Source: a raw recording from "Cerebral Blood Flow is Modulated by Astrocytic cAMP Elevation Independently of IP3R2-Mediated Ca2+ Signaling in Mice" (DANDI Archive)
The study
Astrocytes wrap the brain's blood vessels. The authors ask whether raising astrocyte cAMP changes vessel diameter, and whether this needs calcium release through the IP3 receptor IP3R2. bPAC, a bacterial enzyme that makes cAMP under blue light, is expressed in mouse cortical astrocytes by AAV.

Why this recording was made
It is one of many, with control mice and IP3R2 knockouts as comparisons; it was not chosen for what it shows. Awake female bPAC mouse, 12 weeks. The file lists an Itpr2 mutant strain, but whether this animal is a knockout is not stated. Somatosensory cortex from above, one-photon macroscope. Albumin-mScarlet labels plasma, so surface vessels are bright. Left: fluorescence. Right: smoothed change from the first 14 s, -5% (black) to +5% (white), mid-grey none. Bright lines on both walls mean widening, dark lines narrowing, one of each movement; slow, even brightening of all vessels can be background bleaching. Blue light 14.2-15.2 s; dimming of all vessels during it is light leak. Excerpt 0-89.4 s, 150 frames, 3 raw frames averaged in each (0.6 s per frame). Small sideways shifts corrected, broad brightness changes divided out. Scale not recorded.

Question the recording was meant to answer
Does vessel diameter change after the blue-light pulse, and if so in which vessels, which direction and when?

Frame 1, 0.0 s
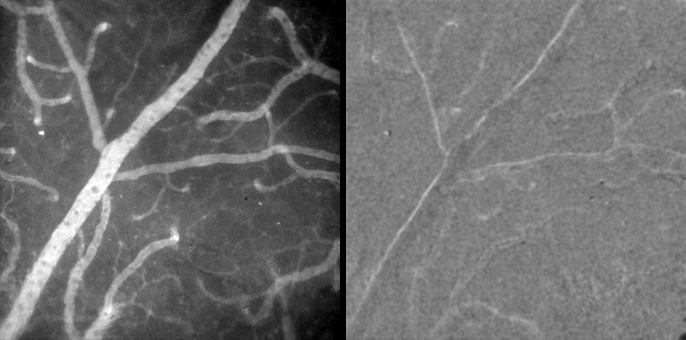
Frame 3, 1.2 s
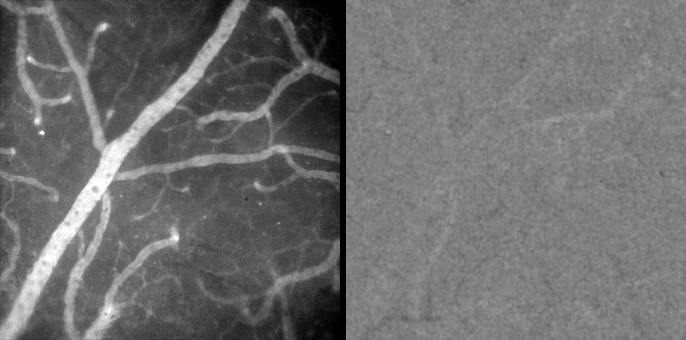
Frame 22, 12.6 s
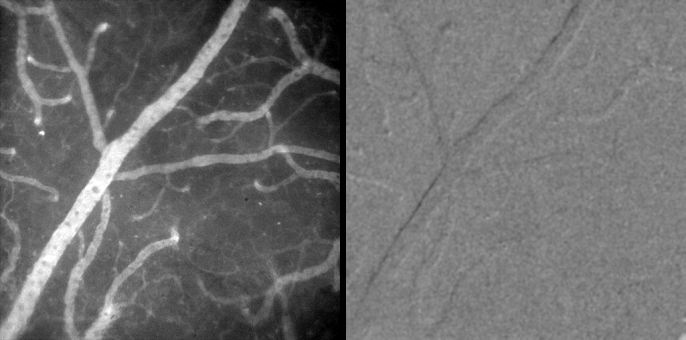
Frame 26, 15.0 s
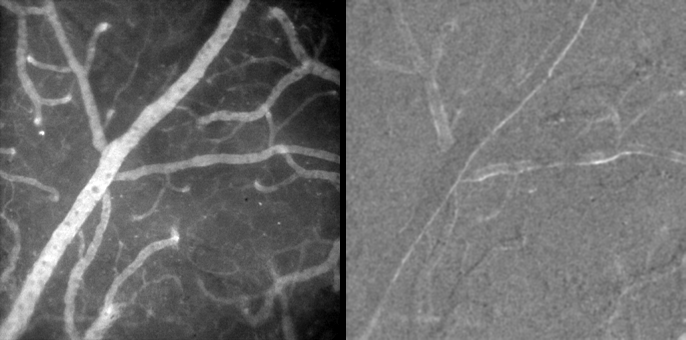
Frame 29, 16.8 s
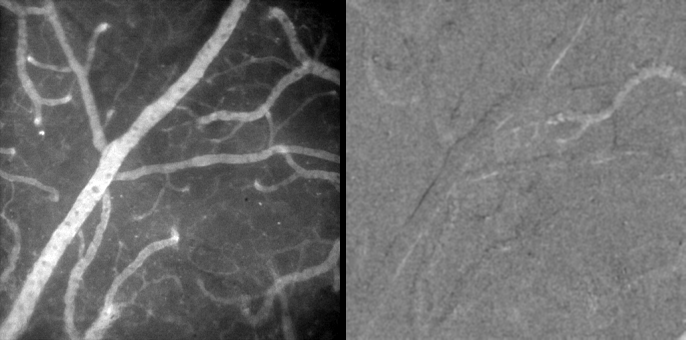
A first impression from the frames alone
One connected vein-like tree swings in calibre every few seconds while neighbouring surface vessels stay still. Frames show: trunk, vessel from above and side branch widen and narrow together by a few percent, often reversing within 1 to 2 s (about -4 to -5% at 22.2 s, then +3 to 4% at 23.4 s), before and after the light; other vessels in the field hold their calibre. Established: venous wall is compliant and follows pressure; slow arteriolar vasomotion usually cycles over about ten seconds. Inference: abrupt venous filling and emptying, perhaps from straining, breathing effort or posture. A swing of this speed without any visible arteriole partner is not explained by the background, and it sets the noise floor for any cAMP claim.

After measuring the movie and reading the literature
One pulsing vessel tree, probably artery not vein
In an awake mouse, one connected set of brain-surface vessels widens and narrows together by a few percent every few seconds while most neighbouring vessels barely change; this looks like ordinary spontaneous artery activity rather than filling and emptying of a vein, although vessel type was not tested directly.

What could not be tested comes first: these data hold no marker, flow direction or pulse to say which vessels are arteries, and no record of whisking, running or breathing. Vessel identity and cause below are inferences.

The observation is real. In the main movie 9 of 25 traced segments (trunk, vessel from above with its twigs, side branch) change width together (mean r 0.83, time-shifted maximum 0.12), equally before the light and after 30 s. Branches and twigs vary by 1.6-3.6%, the trunk by 0.7-1.0%, nine other vessels by 0.4-0.7%. The quoted reversal is confirmed in the branches (-5.7 to +2.1% and -3.0 to +3.7% from 22.2 to 23.4 s) but is smaller in the trunk. The neighbours are not perfectly still: R1 follows weakly. The swings are irregular; the 0.2 Hz peak is not significant.

Processing could matter but is unlikely to have made this. Shift correction and brightness division act broadly, whereas the change is confined to one tree. Averaging three frames at 5 Hz blurs fast changes and prevents a test of aliased heartbeat or breathing. The 89 s excerpt limits frequency resolution. Blur terms and sharpness covary with the tree, but simulated defocus would widen quiet neighbours as much, and an injected 3% change is recovered. In the lower trunk, opposite wall motion is not shown.

The venous reading is not supported. In the main movie, narrower segments change proportionally more (rho -0.88) and lead the widest by up to 0.16 s, as expected for arteries dilating from their branches. Evidence is mixed elsewhere: amplitude scaling repeats in one of the two other movies with enough segments, and the lead is partial or absent in several. Two signs I tried failed to repeat: lumen texture separates the groups only in the main movie, and post-light dilation clearly exceeds spontaneous swings only in one control, marginally in rec_16130365. The tree's large calibre, and its link to a very wide trunk in rec_16130370, would suit a vein. I put artery at about 80%, vein at about 14%.

Spontaneous swings of one group beside quieter vessels recur in 4 of 5 other movies, including 1 of 2 controls (weakly), and are absent in control rec_16130381. They therefore do not require bPAC, though two controls cannot show that cAMP has no effect on their size.

The behaviour is known. The nearest paper, from this same preparation, uses spontaneous diameter change to recognise arterioles; speckle imaging finds such activity strongest in arterial walls. The source paper could not be read. One practical point survives: here the post-light rise is no larger than 11% of spontaneous rises, so this single trial cannot show a light response.

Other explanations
1. Venous filling and emptying from straining, breathing or posture (first reader), about 14%. FOR: widest vessel in the field; wide trunk in rec_16130370; abrupt constriction of large draining veins occurs in awake mice at locomotion (PMC11931294). AGAINST: amplitude largest in twigs; narrow segments lead in the main movie; D is positively skewed (0.34-0.79), so dilations predominate; the remaining vessels would then include arteries that barely move in an awake mouse. No test of vessel type was possible.
2. Movement or focus artefact, about 3%. FOR: blur term and sharpness covary with the tree. AGAINST: opposite signs in branches, opposite wall motion, quiet neighbours, equal defocus sensitivity, no motion correlation.
3. Heartbeat or breathing aliased by 5 Hz sampling, about 3%. Not testable here, since three raw frames were averaged. AGAINST: averaging attenuates it, and irregular events of up to 10% lasting seconds are too large (inference).
4. Blue light or bPAC. Cannot be the general cause: swings precede the pulse and persist after 30 s, and occur in 1 of 2 controls.

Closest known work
Nearest: PMC10487464 (opened, passages). Thinned skull, awake mice, albumin-mScarlet, macroscope, somatosensory cortex; arterioles recognised by morphology, origin and spontaneous diameter dynamics, and spontaneous variation quantified. Same phenomenon and preparation; differs in the optogenetic tool and in not reporting (in the passages read) segment-by-segment coherence or lags.
PMC12361817 (opened, passages): awake mice, laser speckle; 0.05-0.25 Hz activity strongest in arterial walls, weakest in veins, in bursts. Same pattern; differs in measuring speckle flow, not fitted diameter.
PMC7481125 (opened, passages): retrograde pial artery dilation, 1.15 mm/s, awake mice; stimulus-evoked, not spontaneous.
PMC7556878 (opened, passages): spontaneous arteriole fluctuations in awake mice persist after neural silencing.
PMC11931294 (opened, passages): large draining veins decrease early in locomotion; nearest support for the venous rival.
PMC9606131 (opened, passages): the plasma label; artery dilates compared with vein on whisker stimulation.
Left as new: nothing of substance; only a per-segment description of one recording.

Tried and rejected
A 0.2 Hz rhythm: not significant against AR(2). Motion as trigger: no correlation. Focus as cause: see rivals. Lumen texture as an artery sign: failed to repeat in 5 of 5 other movies. Post-light dilation as an artery sign: beyond spontaneous swings clearly in 1 of 6 movies, marginally in another. Connector x as a bridge between swinging and quiet trees: could cross, dive or join; unresolved. Whether rec_16130365 shows the same field was not established. Raw 5 Hz frames and behaviour records not available.

